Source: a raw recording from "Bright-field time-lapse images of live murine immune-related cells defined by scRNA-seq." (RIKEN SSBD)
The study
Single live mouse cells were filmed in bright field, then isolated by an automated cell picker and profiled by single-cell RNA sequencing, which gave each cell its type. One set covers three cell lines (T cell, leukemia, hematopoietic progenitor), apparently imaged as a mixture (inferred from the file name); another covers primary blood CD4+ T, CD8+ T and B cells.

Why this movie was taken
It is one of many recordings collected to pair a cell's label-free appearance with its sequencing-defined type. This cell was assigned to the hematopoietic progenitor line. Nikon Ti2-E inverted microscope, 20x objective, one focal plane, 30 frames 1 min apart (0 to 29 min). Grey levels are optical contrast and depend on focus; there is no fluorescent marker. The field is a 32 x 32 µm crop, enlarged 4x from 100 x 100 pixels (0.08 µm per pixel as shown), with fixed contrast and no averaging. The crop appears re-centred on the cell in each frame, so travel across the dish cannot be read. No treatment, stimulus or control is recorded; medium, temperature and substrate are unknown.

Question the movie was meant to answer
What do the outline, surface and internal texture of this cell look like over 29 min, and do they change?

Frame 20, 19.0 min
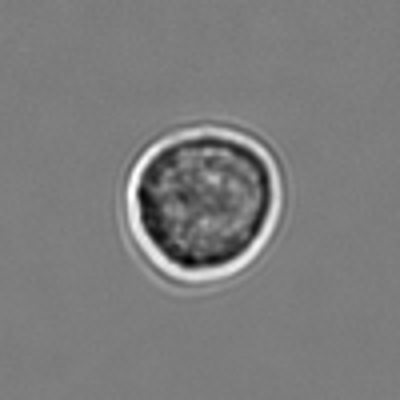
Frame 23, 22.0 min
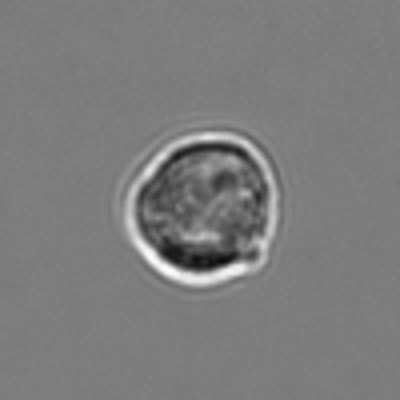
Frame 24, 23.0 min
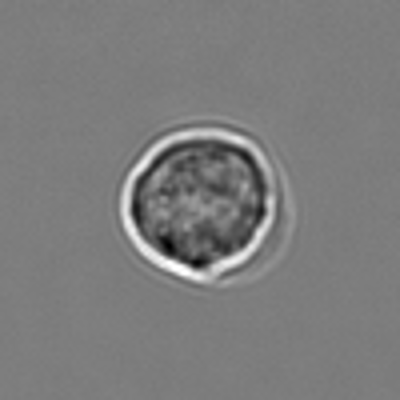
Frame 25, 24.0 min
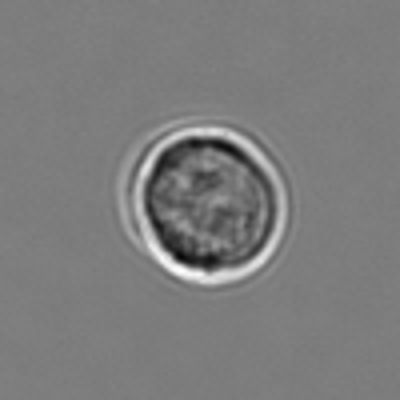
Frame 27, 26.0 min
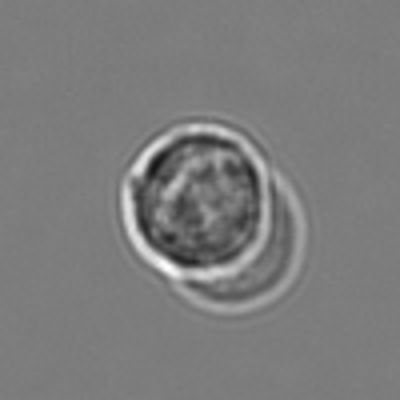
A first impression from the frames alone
Each crescent may be one side of a second, complete cell-sized outline offset from the body, so it could be a displaced image or a near-spherical shell and not a local bleb. Seen: the crescents are 10-12 µm long, about one cell diameter, at 21, 23, 24, 26 and 29 min, although their height ranges from about 1.5 to 4 µm. A second disc of equal size, offset by the crescent height, would give this geometry, whereas a local bleb need not have a base of fixed width. At 26 min the rim of the dome has roughly the curvature of the cell. A pale streak also runs inside the opposite flank, roughly 3 µm in from that margin, which is close to the dome height. At 24 min a faint arc lies inside the flank opposite the crescent, at a depth similar to the crescent height. The notes left both inner features unexplained. Inference: the cell may have jumped during an exposure, or video coding or frame merging may have blended two positions. That would also explain why crescents change side at random, vanish within a minute and leave the body area unchanged. A real alternative is a thin hyaline membrane shell lifted over most of the cell and seen off-centre, or an overlapping out-of-focus cell. No earlier note considered this, and it decides whether the late phase is biology at all.

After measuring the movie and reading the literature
Pale crescents: probably a blended second cell image
In this one film, the pale crescents beside a blood progenitor cell are most likely a faint second picture of the same cell, added by image blending (probably where camera tiles overlap), and not bulges of its membrane.

From about 19 min a round progenitor cell seems to raise a pale dome on one side, then on another, as if large clear blebs circled it. The first reader suspected that each crescent is one edge of a second complete outline. What cannot be tested comes first: only a crop survives, so neighbouring cells, tile borders and raw exposures are out of reach.

The outline evidence is mixed. Six frames have crescents clear enough to fit. At 26 min (f27) the dome fits a circle about the cell's size, shifted 3.7 µm, and continues as an arc inside the opposite flank, above every null placement and equal to a synthetic ghost. That is one of four testable frames. A second (f25) is suggestive; two (f24, f28) show no inner arc, including one that the reader named. Autocorrelation is clear in three of six, marginal in two and absent in one. The observation is partly confirmed.

The stronger evidence is noise in the empty background, which no bleb can alter. It is steady for 14 frames, then falls by a quarter. It falls from top to bottom of the crop in 15 of 15 frames from f16 on, and in none of five other movies. A ramp fits far better than uniform dimming (chi2 about 246 against 868). The weight of a second image calculated from noise alone agrees with crescent brightness (r = 0.92, six frames), although both also rise with time, so six points cannot prove the link. The ramp follows independently measured travel in direction (r = 0.84, eight steps), with poor agreement in some step sizes. The body's contrast declines over the same period.

The best account is that the late frames sum two exposures of a cell that moved between them (0.90), probably because it drifted into the blended overlap of two stitched tiles (0.83). Summing is seen in the noise statistics; tiling is inferred, and the record does not mention it. A same-frame echo is rejected by a positive control. Blending with a neighbouring recorded frame is rejected for strong weights, but not for weights near 0.15.

So processing of the raw data could have produced the crescents, and probably did. The re-centred crop hides it by removing the field position. Some small real blebs, such as the lump at 22 min, may remain. Late shape and texture in this file should not be read as biology.

The nearest paper opened is MIST (PMC5504007), which describes linear blending of overlaps in live-cell mosaics; ghosting of objects crossing a seam is known from video stitching (PMC4732040). Nothing biological is new. The use is a check: a one-directional noise gradient flagged the one affected movie of six.

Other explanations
1. Real hyaline or circling bleb as the main cause (0.07). For: smooth thin crescents, side changes, missing inner arcs in f24 and f28. Against: it cannot change noise in empty background, and would match the noise-derived blend weight only by coincidence. A mixture, with some blebs among ghosts, is not excluded; f23's corner lump and f24 or f28 are candidates.
2. Lifted membrane shell or second out-of-focus cell (0.02). Same argument; side changes each minute.
3. Blending with an adjacent recorded frame (0.03). Late neighbours correlate at no more than 0.11; controls give 0.20 (a = 0.25) and 0.37 (a = 0.35). At a = 0.15 (control 0.08) the test has no power.
4. Same-frame digital echo (<0.01): background self-correlation at most 0.06; echo control 0.29-0.39.
5. Blending of two exposures by another spatially varying process, not tile stitching (0.07, within the 0.90). Not distinguishable without the uncropped field.
6. Lamp dimming or shading (0.02 as the sole cause of the contrast and noise fall). A shading gradient could give a noise gradient, and only uniform dimming was fitted; but shading would not create a second rim.
7. Codec blending (<0.01): would not make a noise ramp with fixed direction.

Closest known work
PMC5504007 (MIST; opened at matching passages), the nearest: live stem-cell time-lapse mosaics at 10% overlap, with linear or non-linear blending of overlaps. Same: the process inferred here. Differs: the passages read do not describe doubled cells.
PMC4732040 (surveillance video stitching; opened at matching passages): objects moving across the seam cause ghosting. Same: mechanism. Differs: not microscopy; seam cutting, not a cross-fade.
PMC9337749 (bleb review; not opened, opening text): the biological rival.
Left as new: nothing biological; only that this particular file carries the artefact, and that background noise can reveal it.

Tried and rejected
- Frame-specific noise drop: no step in crescent frames. I first read this as against blending; the spatial test, whose direction I expected from the stitching idea, changed that.
- Matching each crescent to the previous or next frame's body: ranks 2 to 26, so no support for an adjacent source.
- Inter-frame noise correlation: peaks near 0.1 in early frames and other movies too; read as static pattern and used to recover crop travel.
- First polar script failed at f23; redone.
- Thresholded body area is inflated by the crescents and was not used.
- Not run: a non-uniform shading model, a time-detrended test of crescent strength, and an automated crescent search in the other movies.

